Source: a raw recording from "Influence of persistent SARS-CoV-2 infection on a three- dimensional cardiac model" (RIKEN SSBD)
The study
The authors make cardiac microtissues, 3D sheets of cardiomyocytes, vascular endothelial cells and mural cells differentiated from human iPS cells (line 201B6) and kept in rocking culture. Tissues persistently infected with SARS-CoV-2 and uninfected (mock) tissues are filmed before and after 18 h of hypoxia (<0.1% oxygen) plus 48 h in normal oxygen, a model of ischaemia-reperfusion.

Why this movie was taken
It is the mock tissue before hypoxia, one of four such recordings, one per condition; such videos were used to assess beat rate and contractile motion. Left: transmitted light (inferred from appearance), no fluorescent label, fixed contrast. Right: computed map of the same field, absolute fractional brightness difference from a running 6 s median (black 0, white 15% or more). It marks displaced texture, depends on local contrast, and does not report calcium, voltage or force. 400 frames, 0.15 s apart, 0 to 59.85 s, sampled from about 25 per second and shrunk 3-fold, so fast motion is coarsely sampled. Black frames at 4.95, 5.10, 5.25, 38.55 and 41.70 s are gaps. Scale unknown; no pacing recorded. Whether the after movie shows the same tissue or field is not recorded.

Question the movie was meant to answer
Does the uninfected tissue move before hypoxia and, if so, how often, how regularly and where in the field?

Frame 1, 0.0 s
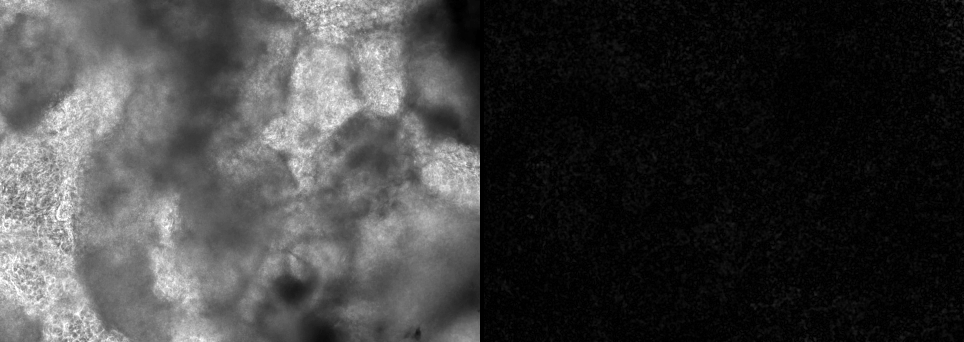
This cardiac microtissue is a small, layered sheet of human iPS-derived cardiomyocytes, endothelial cells and mural cells, and here it sits at or very near its resting position. The motion map is almost empty, with only faint, evenly scattered grain, so no region is displaced from its 6 s median posture. That fits diastole between beats, but one frame cannot separate a relaxed beating tissue from a quiescent one.

The sheet is uneven: thin areas resolve into fine, cell-scale texture, while thicker or folded masses absorb and scatter the light and blur. Cell types cannot be told apart without labels.

In iPS-derived cardiomyocytes generally, spontaneous depolarisation opens L-type calcium channels, calcium released from the sarcoplasmic reticulum engages the sarcomeres, and gap junctions pass the excitation on, so coupled cells shorten nearly together. Endothelial and mural cells do not drive the beat; they probably contribute matrix, paracrine support and passive mechanical load, and may be carried along by it.

This uninfected, pre-hypoxia recording supplies the baseline: whether the tissue contracts without recorded pacing, how regularly, and whether as one unit or in patches. Thick, low-contrast regions could move yet register weakly, so an empty map there is weaker evidence of stillness.

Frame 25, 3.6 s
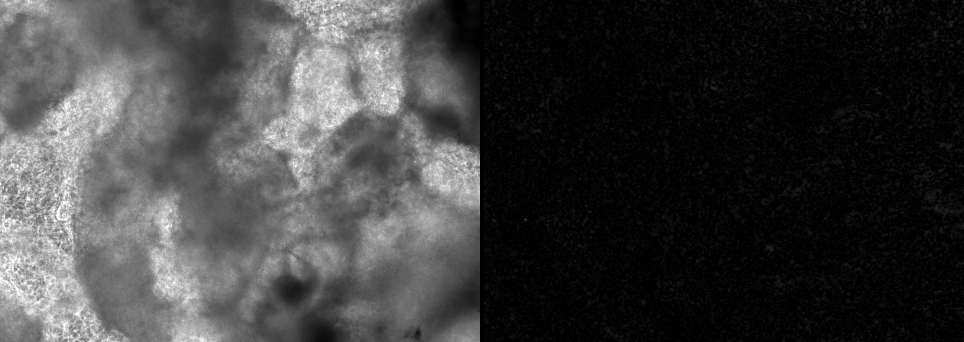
The tissue stays at rest, with no contraction through 3.6 s. Followed every 0.15 s, the fine texture in the thin areas and the borders of the thicker masses hold their positions and the map stays near its grain. A contraction lasting a few tenths of a second would have been caught at this spacing, so the cardiomyocytes are either in a long diastolic interval, beating rarely, or quiescent; only a very weak twitch could be missed.

At 3.6 s slightly more coherent, streaky signal appears over the tissue on the right side. The texture there has not measurably shifted since 3.0 s, so this is probably a small offset between the resting tissue and its 6 s median posture rather than the start or tail of a contraction. A faint ring drifting over the left side moves steadily and does not return, which suggests something suspended in the medium rather than cells shortening.

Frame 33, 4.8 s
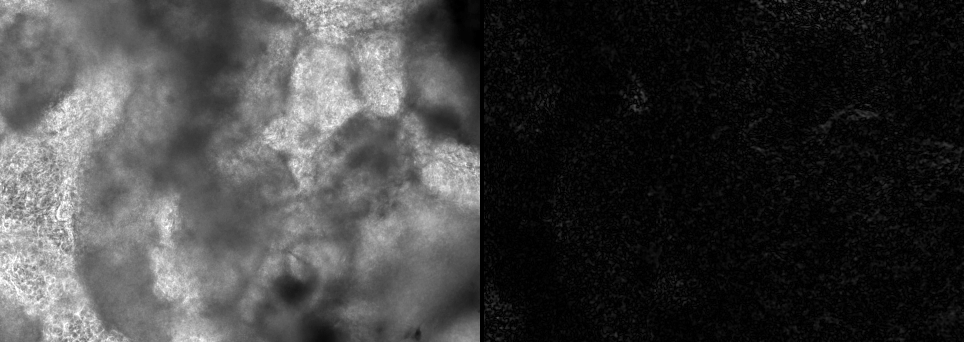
The cardiac tissue contracts and relaxes: this uninfected sheet does beat, with no recorded pacing. Slight displacement appears first along the upper margin at 3.75 s. By 3.9 s the whole field is moving, and at 4.05 s displacement peaks, largest in the thick right-hand tissue. Regions move in different directions, the right and upper tissue one way and the lower left the other, so the sheet is deforming rather than sliding as one piece. The motion is still strong at 4.2 s, has mostly recovered by 4.35 s, and leaves about a tenth of the peak displacement in the right-hand lobe at 4.8 s.

Apart from the faint start at the upper margin, onset is nearly simultaneous across the field, within one 0.15 s step. This suggests cardiomyocytes electrically coupled through gap junctions, although passive pulling could carry non-contracting regions along. The lower left edge recoils a little later than the rest. The slowing recovery probably reflects calcium removal by SERCA and sodium-calcium exchange, crossbridge detachment and viscoelastic recoil.

The sheet was still until 3.6 s, so this is the first beat of the recording. Full quiescence is ruled out, but one beat gives no rate.

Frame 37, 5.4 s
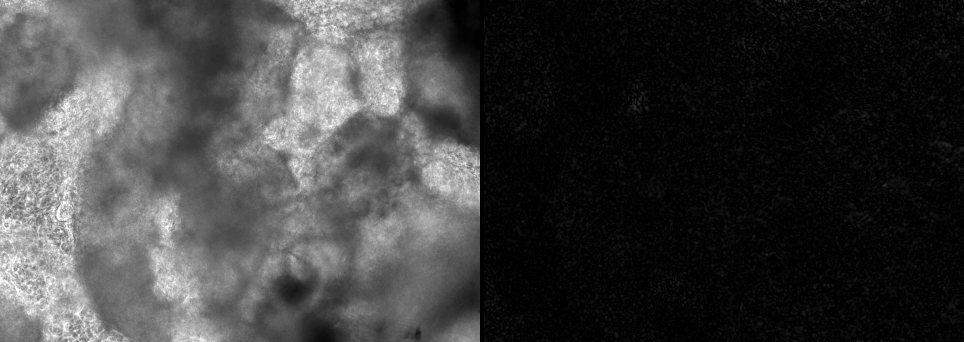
The tissue continues its relaxation but has not quite finished it. Displacement of the thick right-hand lobe has fallen from about a tenth of its peak at 4.8 s to about 7 percent at 5.4 s, and the faint signal at the lower left edge has faded to grain. The sheet therefore returns close to its resting posture, so the earlier movement was a reversible contraction rather than a lasting shift or drift of the tissue.

The last part of the return takes much longer than the main recoil, which was mostly over by 4.35 s. Probably most crossbridges had already detached by then, leaving slow calcium removal and viscoelastic creep of the matrix and non-muscle cells to finish it, but motion alone cannot separate these.

The views between 4.95 and 5.25 s are missing, so a very brief twitch could be hidden there. No second beat is seen, so the rate remains open.

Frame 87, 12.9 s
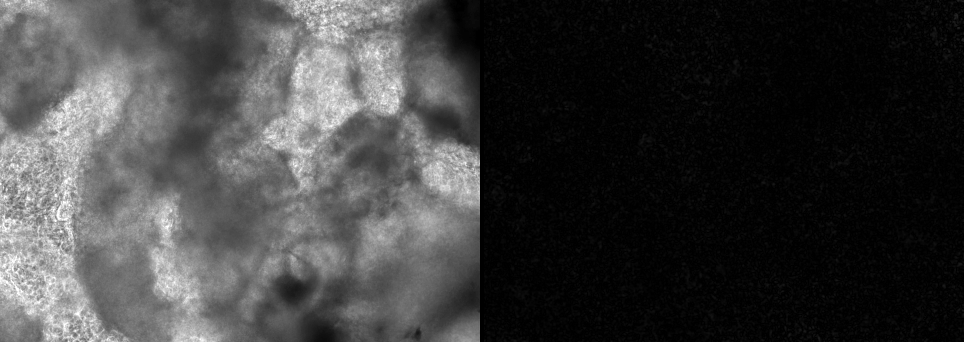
The tissue rests in a long diastole while its thickest part goes on settling. The streaks near the right-hand lobe sink into the map's grain by 6.6 s, but the texture itself keeps creeping back: the lobe still holds about 6 percent of its peak displacement near 7 s, 4 percent near 10 s and 3 percent near 13 s, while the lower left edge and the thick mass show no such tail. Such a slow, regional return outlasts an ordinary calcium transient, so it is probably viscoelastic creep in a thick, loaded region rather than continuing crossbridge activity.

No contraction occurs from 5.4 to 12.9 s, at views every 0.15 s. The cardiomyocytes therefore beat slowly or in isolated events. In iPS-derived cardiomyocytes generally, weak inward-rectifier current and a variable funny current leave the membrane depolarised and spontaneously active (PMC10751953, PMC8235371), and spontaneous calcium release can add to this drift toward threshold. Here the drift may be slow, or the initiating cells may fire irregularly; cooling during filming is another possible cause.

One beat still gives no rate.

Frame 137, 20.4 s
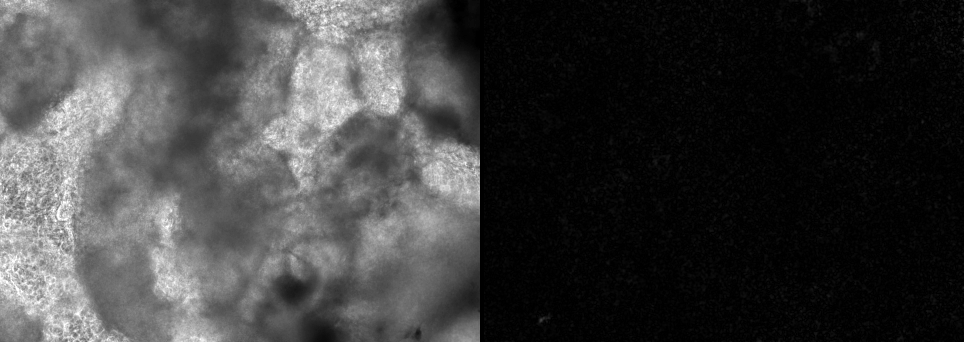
The tissue remains in diastole, with no contraction in any view from 12.9 to 20.4 s. The right-hand lobe border shifts only slightly, and in the direction of further relaxation, while the thin-area texture stays in place. The cardiomyocytes are therefore not slowly shortening into a sustained contracture, which the running median could hide.

No beat fell between views, which are 0.15 s apart, so the pause since the contraction that began at about 3.8 s now exceeds 16 s, equivalent to fewer than four beats per minute. That favours sparse, perhaps irregular firing, probably with pacemaker-like cells depolarising slowly or failing to excite their neighbours; silent electrical activity would not show.

A faint ring crosses the thin left area and leaves at its edge by about 18 s, probably suspended material. A tiny spot near the lower left edge creeps slowly across fixed texture over several seconds before it brightens at 20.4 s, so it is probably another particle rather than a local twitch.

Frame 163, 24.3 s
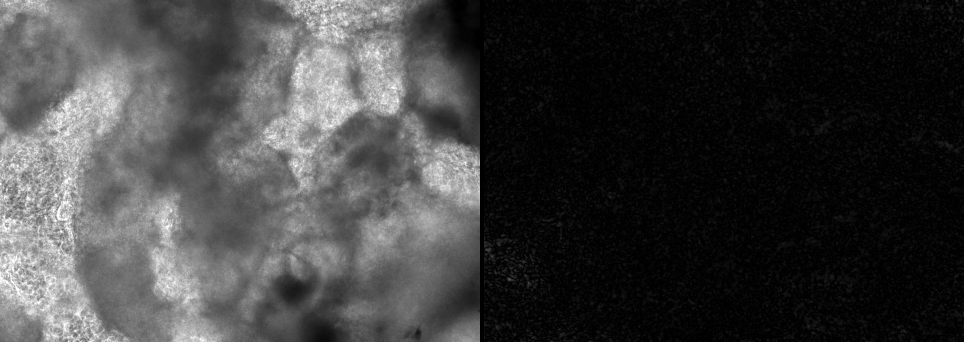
The tissue stays in diastole until about 24.2 s, then shows a faint, coherent displacement at 24.3 s. It lies in the thin, finely textured region at the lower left edge; weak streaks near the right-hand lobe and right edge go with hardly any measurable shift of the texture there. Because the lower-left signal follows fixed tissue texture, unlike the drifting rings seen in this interval, it is probably real movement of the sheet.

The tissue was quiet in every view up to 24.15 s, so this is not the tail of an unseen beat. It could be the first shortening of a second beat, or a weak local contraction tugging on its surroundings. The left edge leads here, whereas the first beat began faintly along the upper margin and reached the lower left with the rest. That might mean cardiomyocytes near the lower left edge are activated first, but the thin area's strong contrast also favours detection.

If this belongs to a beat, it begins about 20.5 s after the first, with none between. The tiny spot seen at 20.4 s keeps drifting slowly toward the edge without recruiting the sheet.

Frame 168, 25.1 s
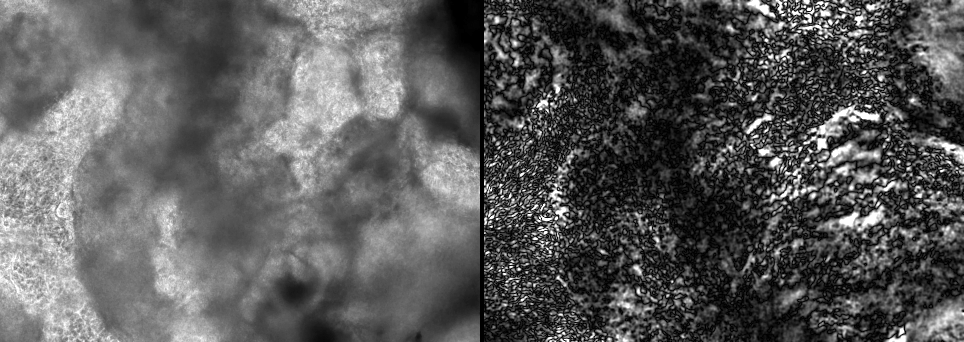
The tissue contracts a second time, in two steps. Movement grows locally in the lower-left region at 24.45 to 24.6 s and is held at the field edge at 24.75 s, while weak motion appears along the upper left. In this early step the corner moves inward while the thin tissue above it and the thick mass beside it move toward the corner. They converge, so cells inside the field are probably shortening there; a pull from outside would draw them all the same way. At 24.9 s the left, upper left and upper centre are clearly displaced while the right lags, and by 25.05 s the whole sheet is strongly displaced. The thin left tissue now reverses direction, as the larger mass takes over.

The lead of roughly half a second is long for ordinary conduction through well-coupled cardiomyocytes (about 0.2 m/s in paced iPS-derived sheets, PMC7511828). Probably a weakly coupled patch fired first and excited the larger mass only after a delay, or the two fired independently. The main recruitment then crosses from left to right in about 0.2 s, less simultaneous than the first beat.

The sheet-wide beats begin about 21 s apart, near three per minute, with none between; one interval cannot establish regularity.

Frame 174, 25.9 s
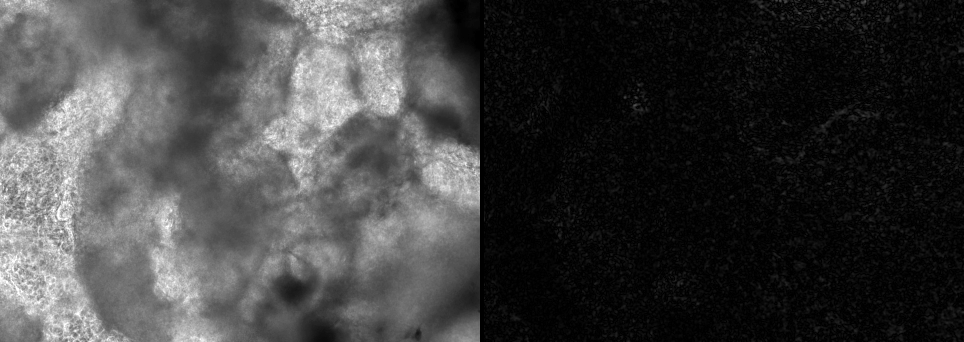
The tissue finishes the fast part of its second sheet-wide relaxation. Contraction is still strong at 25.2 s, and the right-hand lobe falls to about 40 percent of its peak by 25.35 s and about 17 percent by 25.5 s. The remainder goes slowly, with about 10 percent left at 25.95 s, most visible along the lobe border and the upper thin tissue. The first beat had the same fast recoil and slow tail, which suggests a reproducible relaxation process, probably rapid crossbridge release as calcium falls, then slower calcium clearance and viscoelastic creep. In paced sheets of iPS-derived cardiomyocytes relaxation also has a fast and a slow phase (PMC7511828).

Relaxation is uneven. At 25.35 s the far-left thin area and upper left are nearly quiet, while the edge of the thick mass beside the thin area and the right-hand lobe remain displaced. The left side also began to move first, so it may simply finish first; the thicker regions may also carry more passive load.

The early-moving lower-left patch shows no separate second contraction, so it does not fire repeatedly here.

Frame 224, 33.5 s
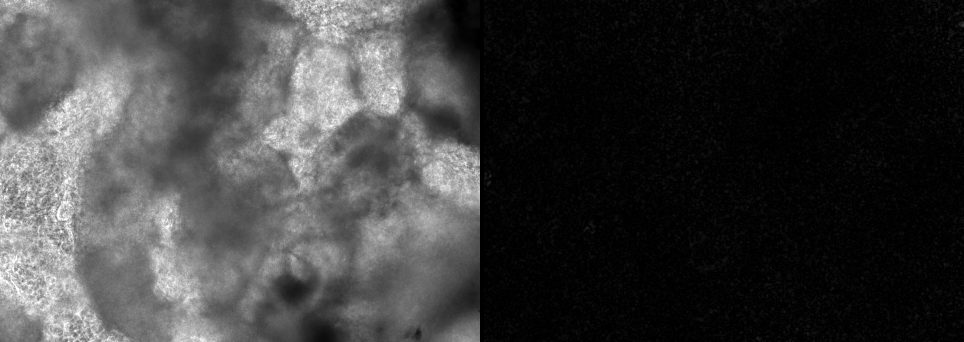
The tissue settles after its second beat and enters another long diastole. The residue along the right-hand lobe border sinks into the map's grain between about 27 and 28.5 s, though the lobe is still creeping back then, with roughly 4 percent of its peak displacement left. No contraction appears in any view through 33.5 s, and the thin-area texture keeps its resting position. As after the first beat, a single contraction is followed by quiet rather than a burst.

In iPS-derived cardiomyocytes generally, refractoriness lasts around a second or less. The cells have therefore probably been excitable for most of this pause and lack a trigger, rather than still recovering. The early-moving lower-left patch is also still, so it is not contracting repeatedly and failing to excite the larger mass; silent electrical activity would not show.

A faint ring drifting past the lobe at 27.1 to 28.5 s is probably suspended material. With no third beat yet, regularity remains untested.

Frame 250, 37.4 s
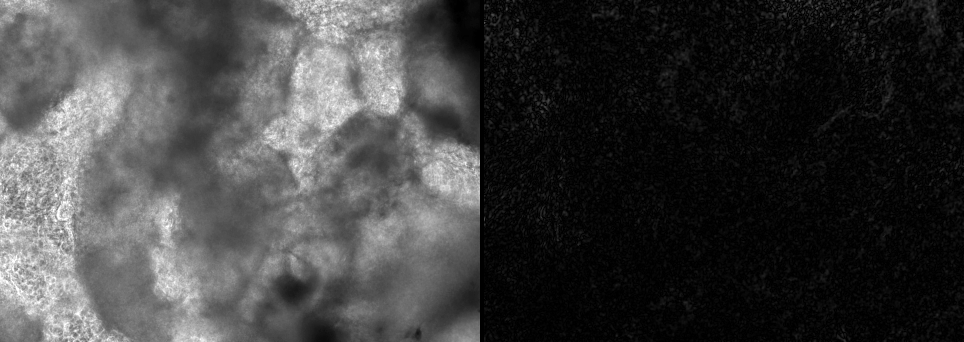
The tissue stays in diastole through 37.2 s, then shows faint but widespread displacement at 37.35 s. Fine texture shifts across the upper left, the thin left area and the upper margin, with a smaller shift at the right-hand lobe border. Nearly the whole sheet leans slightly toward the upper left, as though tissue there is starting to shorten and draws the rest along. Because these separate regions move along their own fixed texture, the sheet itself is moving, unlike the rings drifting over the tissue from 34.8 s.

The sheet was quiet one view earlier, so this is not the tail of an unseen beat. It is probably the onset of a third beat, although a slight shift of the culture or medium is possible. Here the upper left is more involved than the lower-left patch that led the second beat, and that patch shows no early local contraction. If cardiomyocytes are driving this, activation does not always begin in the same place.

If it is a beat, it follows the second by about 12.5 s rather than 21 s, pointing to irregular firing.

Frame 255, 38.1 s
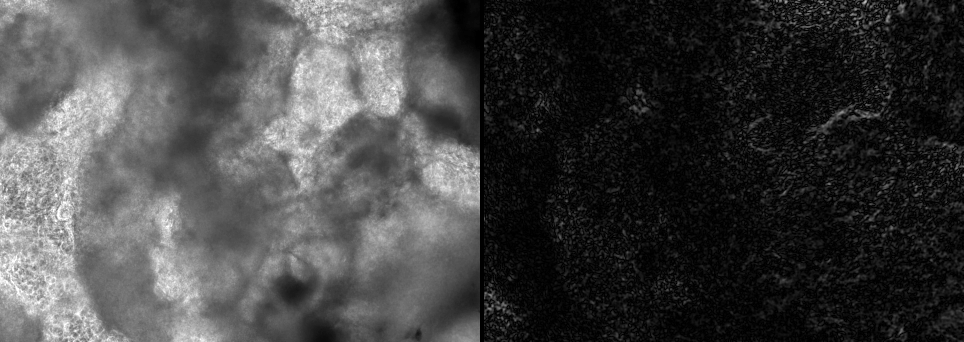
The tissue contracts a third time, so the faint displacement at 37.4 s was its onset. Movement covers the whole sheet by 37.5 s, is strongest at 37.65 to 37.8 s, has fallen to about 40 percent of its peak in the right-hand lobe by 37.95 s and leaves a weak residue at 38.1 s, mainly along that lobe's border. Shortening again outpaces the end of relaxation.

The lower-left patch does not lead this time: its edge rises together with the rest of the sheet, and it is still displaced at 37.95 s, when much of the neighbouring thin area has eased. Sheet-wide beating therefore does not need the early local movement seen before the second beat. The trigger site probably varies, or lies elsewhere or outside the field; near-simultaneous motion suggests good coupling once excitation starts.

Sheet-wide onsets are now about 21 and 12.5 s apart, with no beat in between, so spontaneous firing is slow and, on two intervals, irregular.

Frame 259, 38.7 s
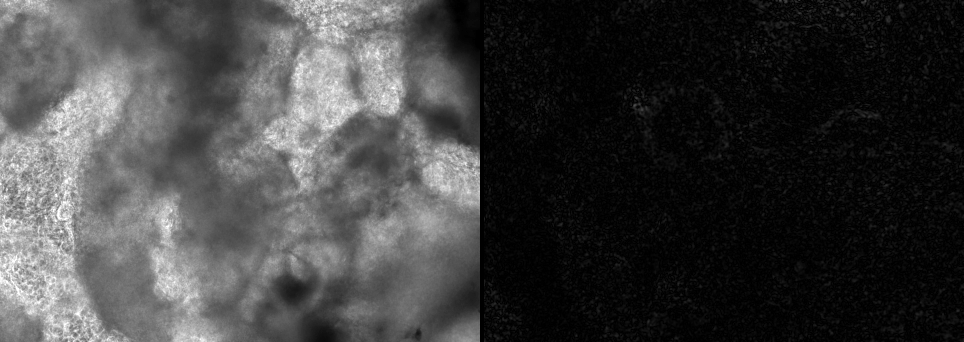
The tissue relaxes further from its third beat but keeps a small residue at 38.7 s. Displacement fades across the sheet from 38.1 s: the broad texture on the right and the lower-left edge sink nearly into the map's grain, while the right-hand lobe border and the upper thin tissue still hold roughly a tenth of their peak shift. As in both earlier beats, these regions are the last to settle. The repeated tail probably reflects slow removal of residual calcium plus viscoelastic creep in a thick, heavily loaded region, although the border's strong contrast also makes small displacements easier to see there.

The decline is smooth, with no visible after-contraction, apart from one missing view at 38.55 s. So although the intervals between beats vary, each contraction ends in a similar way, suggesting irregular triggering rather than disturbed relaxation.

A faint ring over the upper central tissue does not follow this fading and is probably suspended material.

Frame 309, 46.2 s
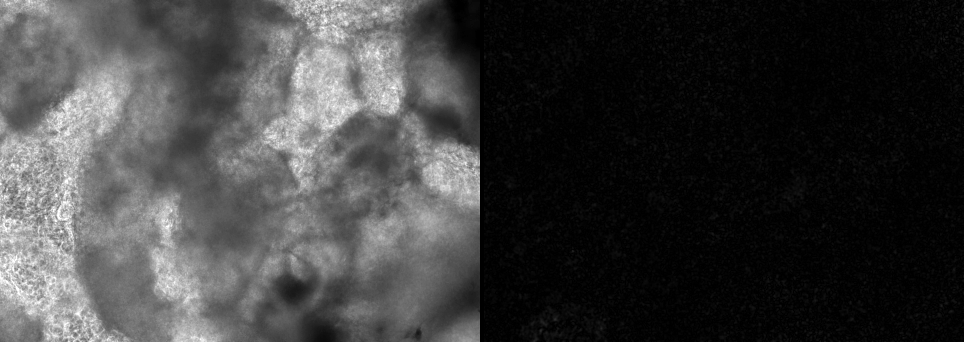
The tissue finishes relaxing after its third beat and rests in diastole. The trace along the right-hand lobe border sinks into the map's grain by 39.9 s, when the lobe still holds about 5 to 6 percent of its peak displacement, and it then creeps back over several more seconds. No view through 46.2 s shows a contraction, and the thin-area texture keeps its resting position, so the cells show no sign of sustained shortening.

All three beats have now been followed by quiet, with no run of rapid beats. Probably each contraction comes from a rare trigger, and the cardiomyocytes then wait, excitable but unstimulated, for the next. About 9 s have passed since the third onset, less than either earlier interval, so this pause does not yet show whether firing is slowing or speeding up.

The faint signal at the lower edge at 46.2 s is the ring, which has drifted steadily down the sheet and is leaving the field. It is therefore probably suspended material rather than a local contraction like the one before the second beat.

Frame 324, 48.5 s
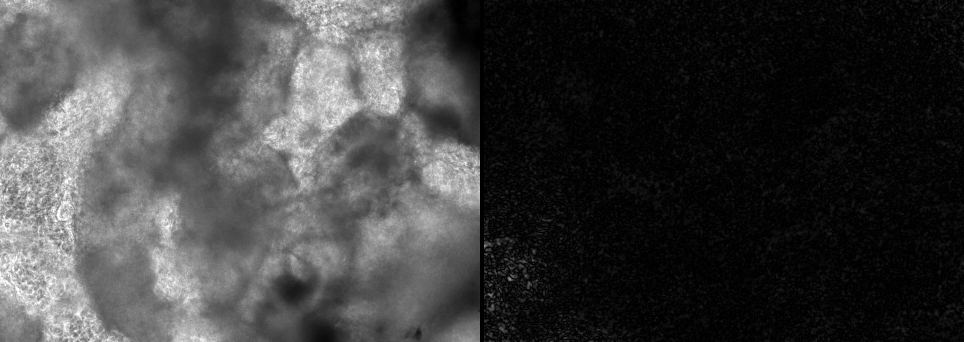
The thin lower-left tissue moves again after a quiet diastole, the same region that led the second beat. The sheet shows no displacement through 48.0 s; by 48.5 s fixed texture is shifted at the lower-left edge, fading inward, with only weak movement elsewhere.

This is unlikely to be the tail of a missed beat: under half a second has passed since the tissue was quiet, and earlier tails lingered at the right-hand lobe border, which is barely displaced now. More likely, cardiomyocytes in this patch or just outside the field have begun shortening and are tugging on their neighbours. That strengthens the idea of a recurring local trigger there, though not the only one, since it did not lead the third beat. A pull from outside the field remains possible.

Whether the larger mass will follow is not yet visible. If it does, the interval would be about 11 s, close to the previous 12.5 s; if not, this would be a failed or purely local excitation.

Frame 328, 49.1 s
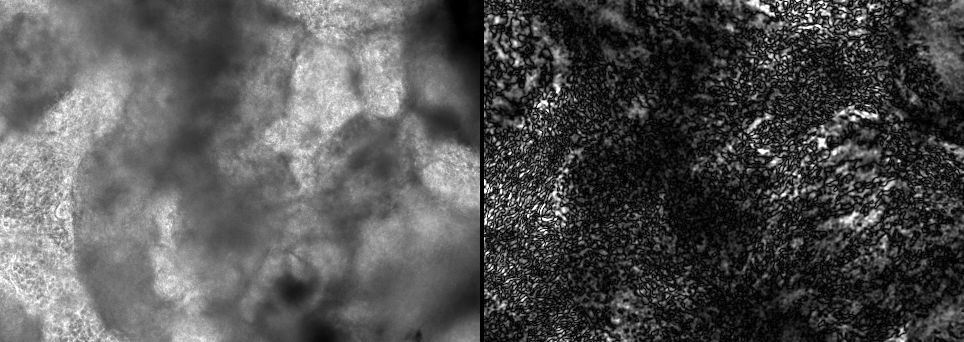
The tissue contracts a fourth time, so the local movement at 48.5 s was a prelude to a sheet-wide beat rather than a failed excitation. Displacement in the lower-left patch builds at its edge through 48.6 to 48.75 s and persists at 48.9 s, when weak motion also extends up the left side. As before the second beat, the corner moves inward while the thin tissue above and the thick mass beside it move toward it. The right-hand lobe is still almost quiet then, yet by 49.05 s the whole sheet is strongly displaced and the thin left tissue has reversed direction.

This repeats the second beat's sequence, with a similar lead of about half a second, making chance coincidence of two independent sources less likely. The converging motion favours cells shortening inside the field over a pull from outside it. Probably a weakly coupled patch there excites the larger mass after a delay; a shared trigger elsewhere remains possible.

Sheet-wide onsets are now about 21, 12.5 and 11.6 s apart. The last two are similar, but no beat fell in the first, longer pause, so the firing over the whole record so far is irregular.

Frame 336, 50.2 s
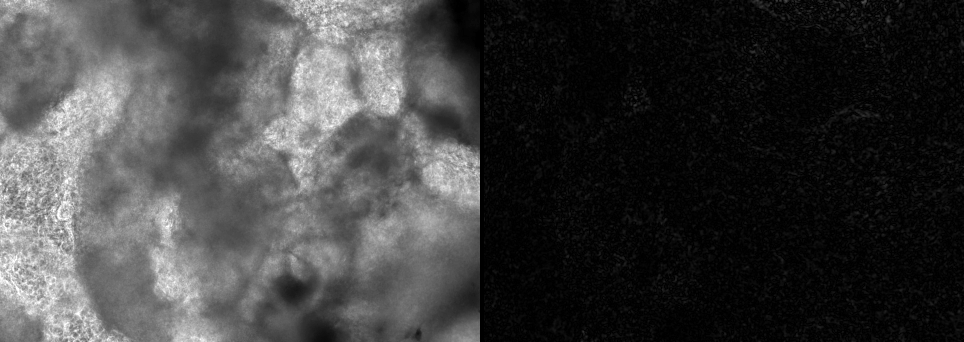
The tissue completes the fast relaxation of its fourth beat and is nearly back in diastole. Displacement peaks at 49.2 s, is still substantial at 49.5 s, has mostly recoiled by 49.65 s, then fades to a weak trace along the right-hand lobe border by 50.2 s, somewhat under a tenth of its peak. This fast recoil and slow tail now follow all four beats, so relaxation stays consistent although the intervals vary.

Relaxation is again uneven: at 49.5 s the upper left and far-left thin area have largely eased, while the edge of the neighbouring thick mass, the lobe and the right edge remain displaced, as in the second beat. Both beats began at the lower left. In the third, the lower-left edge started with the rest and stayed displaced late. Relaxation order may therefore partly follow activation order, as expected if cells activated first also finish their calcium transients first. Load must matter too, because the thin left area also eased somewhat early in the third beat without having led it.

The lower-left patch shows no separate second movement, and no after-contraction is visible.

